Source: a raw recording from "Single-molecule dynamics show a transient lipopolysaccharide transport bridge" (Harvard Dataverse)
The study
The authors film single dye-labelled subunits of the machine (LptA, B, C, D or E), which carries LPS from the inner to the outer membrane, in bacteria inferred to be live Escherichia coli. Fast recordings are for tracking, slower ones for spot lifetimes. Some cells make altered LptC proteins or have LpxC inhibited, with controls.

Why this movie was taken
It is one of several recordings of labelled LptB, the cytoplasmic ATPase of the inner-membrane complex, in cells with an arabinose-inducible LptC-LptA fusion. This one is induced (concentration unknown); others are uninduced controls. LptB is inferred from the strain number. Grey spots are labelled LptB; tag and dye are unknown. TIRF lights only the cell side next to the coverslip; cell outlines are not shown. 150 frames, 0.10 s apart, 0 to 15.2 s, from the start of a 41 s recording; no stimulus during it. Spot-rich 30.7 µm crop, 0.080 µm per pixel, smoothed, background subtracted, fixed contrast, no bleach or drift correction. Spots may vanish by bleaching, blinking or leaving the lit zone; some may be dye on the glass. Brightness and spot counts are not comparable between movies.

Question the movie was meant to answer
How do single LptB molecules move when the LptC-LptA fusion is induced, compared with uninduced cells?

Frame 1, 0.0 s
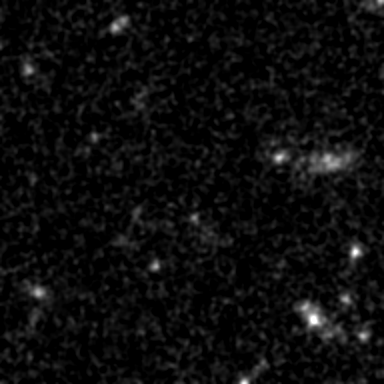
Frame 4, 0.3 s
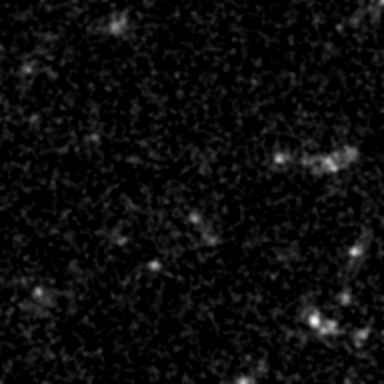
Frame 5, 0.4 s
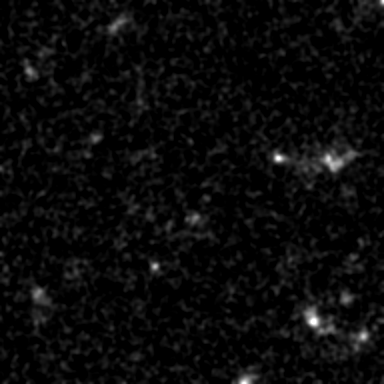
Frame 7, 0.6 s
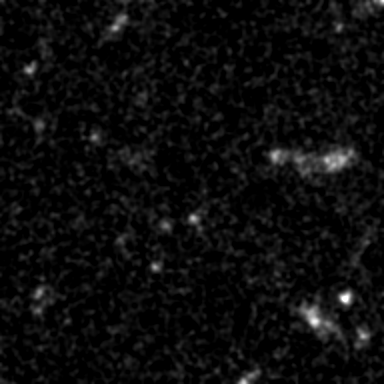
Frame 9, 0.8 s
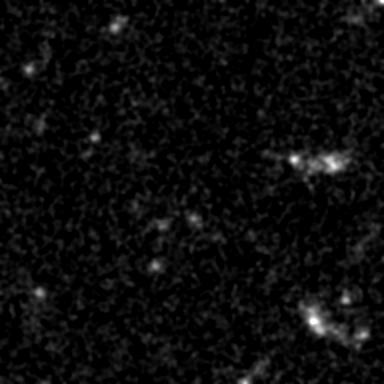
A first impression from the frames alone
LptB is held, lost, and held again at nearly the same place, the second time after travelling there. Frames: a peak keeps its place from 0 to about 5.0 s and then drops to haze level. From 13.0 s another peak moves about 0.7 µm along the cell and is compact by 13.7 s. It settles within about 0.3 µm of the old site and remains to 15.2 s. Its travel argues against dye on the glass, and the gap of more than 8 s is long for simple blinking. Inference: an anchored LptFG may stay in place while LptB subunits exchange on it. That would mean the anchored complex outlives its ATPase occupancy. A chance stop in one 5-7 µm cell remains possible.

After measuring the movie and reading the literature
Two protein stops close by, not one site
In one bacterial cell a labelled transport protein sat still for five seconds and vanished, and about nine seconds later another moved in and stopped nearby, but the two stops are about 0.3 micrometres apart and the closest similar events are in uninduced control cells, so this single case does not show that a fixed machine swapped its motor.

Tests that could not be run come first. Subunit exchange needs an LptF or LptG marker, two-colour LptB, single-dye calibration and the recording after 15.2 s; none is available. The test that could be run, whether both stays share a position, came out against the claim.

LptB is the ATPase that powers lipopolysaccharide transport; docking to the outer membrane should stop its movement. The first reader saw one LptB peak held, lost and replaced, and inferred that anchored LptFG outlived its ATPase.

The events are seen, once, in one cell. A peak is held until about 5.0 s and lost abruptly; there is no new hold for over 8 s, apart from brief passages. A bright spot then travels 0.8-0.9 um and rests for the clip's last second.

The places differ. After drift correction the separation is 0.31 um (0.28-0.34) with one spot and 0.28 um (0.26-0.31) when a neighbouring lobe is modelled, similar without haze subtraction; all 12 fits exclude zero. A motionless complex cannot be at both places. A slowly moving or confined one could: the last second of the first stay gives a smaller separation, 0.24 um (0.17-0.32). The second spot is about twice as bright. Another mover merged with the first peak just before its loss, so the cause of that loss is unknown.

Is nearness surprising? For one pre-specified pair chance is about 2-5%, which goes against my reading. Counting eligible pairs in large lit regions, 2 of 39 in the five other movies are this close, against 0.94-1.10 expected. With the reported event it is 3 of 43 against 1.05-1.23, P 0.09-0.13: a possible excess, too small to claim or dismiss. Other induced movies give 0 of 27; both other cases are in uninduced cells.

Processing could matter. Smoothing, 2x enlargement and clipping blur spots and cap brightness; TIRF projects a curved membrane, so true distances may be larger; the 15.2 s excerpt cuts the second stay. Averaging a moving peak could shift its centre, but every time window gives an offset. None of this plausibly creates the moving arrival.

I favour two separate arrests that happened to be close (about 65%), then capture by a shared neighbourhood (19%). Exchange on one anchor is about 6%. LptB movement was seen; exchange was not.

The nearest paper I opened, PMC5147803, reports TonB and FepA confinement on this scale, without re-occupancy. The source could not be opened; its title reports transient bridges, so stop-and-go LptB is expected. What remains is one close pair of stops, not a new process.

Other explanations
1. Capture of a second whole LptB-containing complex in the same envelope neighbourhood (about 19%). FOR: 3 of 43 pairs against about 1.1 expected; per-cell chance 2-5%; TonB and FepA are confined within 0.27 and 0.18 um radii (PMC5147803). AGAINST: the excess is not significant, is 0 of 27 in the other induced movies, and its other two cases are uninduced.
2. LptB exchange on one persistent, slowly moving or confined anchored LptFG (about 6%). FOR: vacancy then mobile arrival; separation slightly smaller at the end of the first stay; a confined anchor could shift by 0.3 um. AGAINST: the offset; LptFG unlabelled; bleaching would leave LptB in place; a whole complex arriving looks identical.
3. The same complex shifted about 0.3 um while dark and regained signal from its second LptB dye (about 4%). AGAINST: the second spot was seen arriving from 0.8-0.9 um away, though identity is ambiguous in frames 133-134.
4. Dye on glass, blinking or stage drift (about 3%). AGAINST: moving arrival; drift correction does not bring the stays together.
5. Geometry or lighting making stops easier to see there (about 3% alone). AGAINST: haze weighting raises chance only slightly.

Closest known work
Nearest opened: PMC5147803 (passages read). Same: single-molecule tracking of envelope proteins in live E. coli, with confinement at the 0.2-0.3 um scale. Different: TonB and FepA, no re-occupancy after loss. Left as new after it: only one unexplained close pair of LptB stops, not a demonstrated process.
PMC10842706 (source, not openable): same data; its title reports transient bridges, so stopping and leaving by LptB is expected. Site re-use could not be checked.
PMC12498426 (opened): in vitro LptC dynamics and LptB2FGC stability; cites the in vivo lifetime result; no LptB exchange in the passages read.
PMC8727689 (opened): without LPS synthesis the Lpt bridge disassembles and LptA and LptD are degraded; bulk blots, no single molecules in the passages read.
PMC12738788 (opened): LptB2FG(C) structures; no tracking in the passages read.
PMC13742822 (opened): short record only, no match.
PMC11912417 (opening only): immobile LPS and OM proteins segregate; no Lpt tracking seen.
From memory only, a lead: MotB stator turnover at a persistent flagellar motor (Leake et al. 2006) is the known kind of anchored complex outliving its subunits; a check did not return it.

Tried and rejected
Whole-frame Fourier registration suggested about 1 px y drift, which would have shrunk the offset to about 0.2 um, still not zero; it followed changing bright cells, so static spots were used. A regional registration failed on an argument error. The first re-hold search without a vacancy test gave many pairs, apparently mostly one persistent spot fragmented by the tracker; there close pairs far exceeded expectation (for example 9 against 0.47 in movie 009). A check added vacancy; outside the main movie it gave 5 against 2.95, but 2.10 of all that expectation came from movie 003, including very small regions, so my earlier statement that there was no excess leaned on an inflated null. A check restricted region size and removed offsets of 0.1 um or less. The search recovers the reported event (holds 1-51 and 139-150). Pairs within a cell are not independent, so the Poisson values are approximate. The diffusion simulation used a flat outline, D 0.05-0.4 um2/s, and ignored the cell's far side. Lit regions may join touching cells. The gap haze used for subtraction comes from the same movie; dropping it did not change the result.

